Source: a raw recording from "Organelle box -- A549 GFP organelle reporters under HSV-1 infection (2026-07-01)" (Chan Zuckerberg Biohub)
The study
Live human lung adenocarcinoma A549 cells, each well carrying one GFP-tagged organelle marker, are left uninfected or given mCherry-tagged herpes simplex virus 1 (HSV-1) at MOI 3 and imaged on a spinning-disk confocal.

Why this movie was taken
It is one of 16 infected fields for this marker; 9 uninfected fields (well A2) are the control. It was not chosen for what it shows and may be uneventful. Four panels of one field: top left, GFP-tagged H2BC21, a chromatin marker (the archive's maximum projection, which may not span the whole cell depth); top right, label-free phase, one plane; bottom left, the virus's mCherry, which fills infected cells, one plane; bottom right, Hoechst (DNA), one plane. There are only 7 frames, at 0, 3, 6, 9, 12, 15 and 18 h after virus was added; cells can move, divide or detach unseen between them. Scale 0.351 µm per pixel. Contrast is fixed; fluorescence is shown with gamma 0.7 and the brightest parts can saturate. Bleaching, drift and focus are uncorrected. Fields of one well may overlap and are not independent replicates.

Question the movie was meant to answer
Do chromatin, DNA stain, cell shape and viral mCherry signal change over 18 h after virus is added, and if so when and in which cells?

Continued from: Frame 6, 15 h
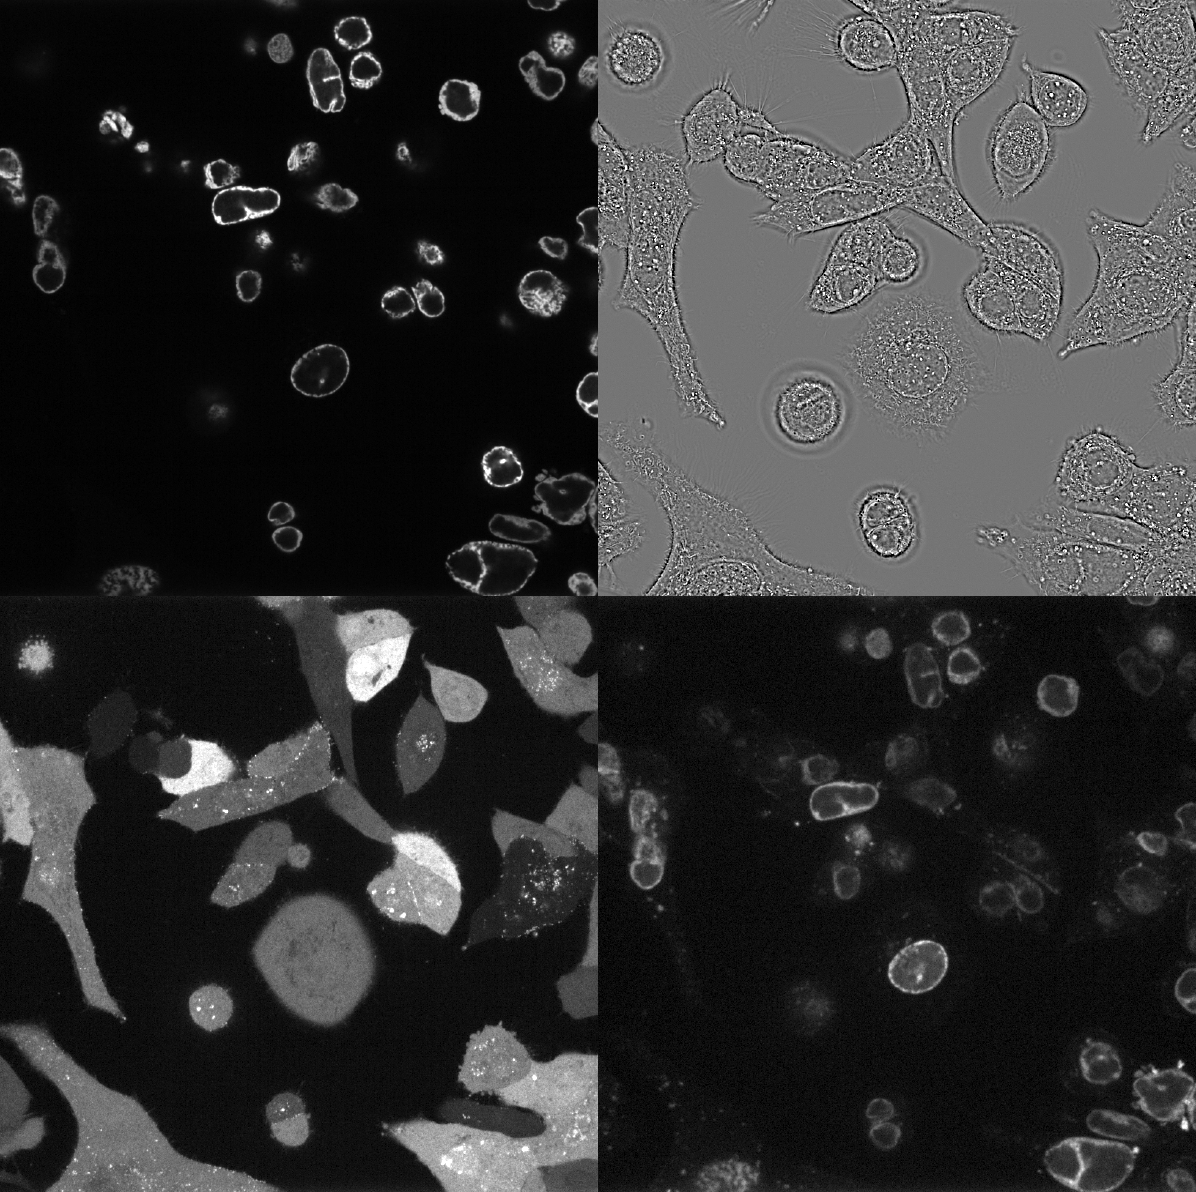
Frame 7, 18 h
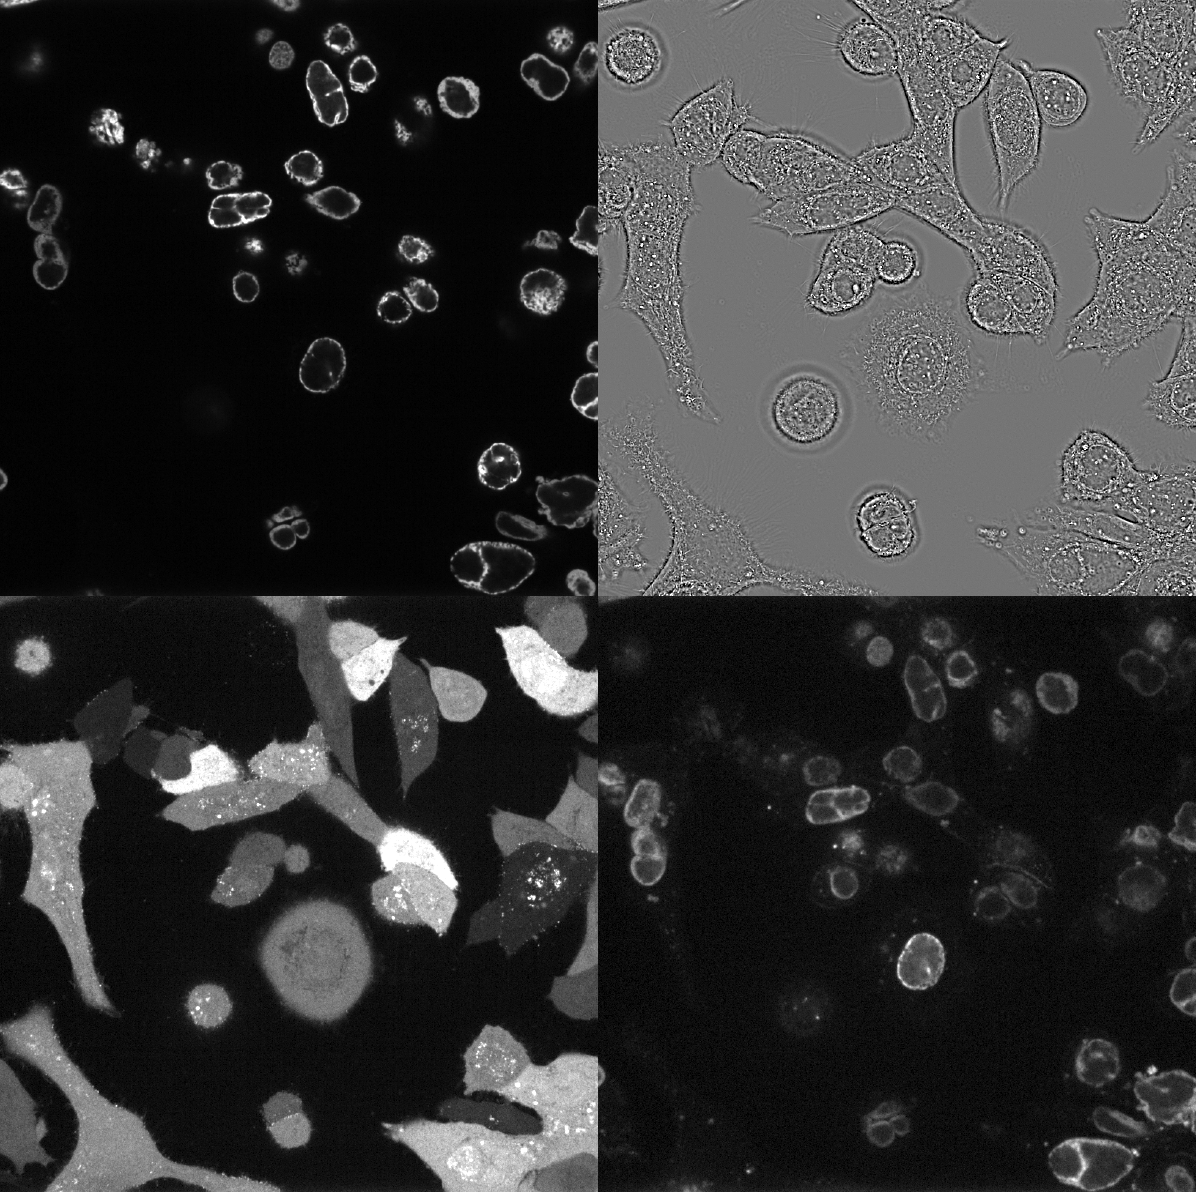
By 18 h most A549 cells are still attached and holding mCherry, but they cover only about 60% of the field, against 83% at the start; late infection has shrunk the sheet without clearing it. Visible nuclei number about as many as at 0 h, with no mitotic figure, whereas uninfected fields kept dividing and gained more than half again. Viral protein still rises unevenly: the cell by the upper right edge has gone from moderate to saturating, as has the upper cell of the cluster. Puncta have gathered inside its lower-left neighbour, and their border line has shrunk to a faint remnant.

Chromatin displacement is also still advancing. In the upper-right cell the voids divided by strands at 15 h have become one, as if compartments had merged. Two central nuclei that looked crumpled at 15 h are now clear H2B and Hoechst rims, probably through late growth of replication compartments, though focus contributes. The nuclei of the lower rounded pair look multilobed again, as at 12 h, which points to rotation or focus more than new fragmentation.

The clumped nucleus remains a set of coarse ribbons in a stretched, attached cell whose mCherry is still faintly present, so apoptosis is unlikely. At least two nuclear protrusions near the lower right persist, without obvious envelope collapse. The rounded cell that had the dumbbell nucleus still lacks clear diffuse mCherry and keeps its mesh, but carries more mCherry specks, perhaps virus or debris on its surface.

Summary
HSV-1 replicates in the nucleus. From other work, its small replication compartments coalesce, push host chromatin outward and enlarge the nucleus (PMC6832731) while viral proteins accumulate. Here, A549 cells began as a spread, incomplete sheet with mesh-like chromatin and no detectable mCherry (0 h). By 3 h several had rounded and H2B showed rounder gaps, still without mCherry. At 6 h contraction became general, cell cover falling from 77% to 64%; mCherry appeared clearly in about a dozen cells and some nuclei hollowed, with both H2B and Hoechst low in the voids. By 9 h nearly all cells were positive and most nuclei had large voids, while the central cell respread. From 12 to 18 h, mCherry kept rising unevenly, puncta multiplied and many nuclei thinned to a chromatin rim, some keeping crossing strands. Blebbing came and went in one rounded cell. Most cells remained attached at 18 h but covered only about 60% of the field. The voids are probably viral replication compartments; no viral DNA or compartment marker confirms this.

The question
Largely answered. Shape changes first, at 3 h in some cells and generally by 6 h. Detectable mCherry and clear displacement of both chromatin and DNA follow at 6 h, become widespread at 9 h and advance through 18 h. In three uninfected fields cells instead spread and divided to 88–97% cover, kept mesh-like nuclei and showed no mCherry, and the rounding clearly seen there was mainly mitotic. The general loss of cover, mCherry and hollowing are therefore tied to infection; two other infected fields also opened and hollowed, though not by 3 h, so rounding that early is less secure, and each condition is one well. The order varies by cell: the slim lower-right cell hollowed by 9 h with almost no mCherry, while a faintly positive cell at 6 h kept its mesh. One rounded cell lacked clear diffuse mCherry at 18 h. Three-hour gaps hide exact onset, and focus affects nuclear size and brightness. General Hoechst dimming is not a viral effect: uninfected nuclei dimmed too, to about half or less.

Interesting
1. Contraction is partly reversible in single cells. The central cell contracted by 6 h and respread by 9 h as its nucleus hollowed; a lower-right cell contracted, spread and contracted again at 15 h. The giant cell flattened but never regained its early spread, and total cover did not recover. Adhesion may first weaken and then be stabilised: the viral pUL7–pUL51 complex supports focal adhesions and slows rounding (PMC5215335). The shape changes are clear; that link is a guess. Image actin and focal adhesions at ten-minute intervals, with UV-inactivated virus.

2. Some nuclei keep chromatin partitions. The large lower-right nucleus retained a strand between voids from 9 to 18 h, whereas the central nucleus had nearly cleared by 12 h and the upper-right one went from divided voids to one by 18 h. Tethered chromatin might stop compartments merging. Focus matters: another elongated nucleus lost its strands at 15 h and showed them again at 18 h. Image in 3D with ICP8 and lamin markers.

3. Diffuse and punctate mCherry vary separately. From 12 to 18 h, a cell near the right edge has dim diffuse signal but bright puncta that gather into a cluster, and lines of puncta at cell contacts appear here and in another infected field. Reporter may collect in lysosomes or viral assembly sites. The pattern is clear, its identity unknown. Co-image LAMP1, a Golgi marker and a viral glycoprotein.

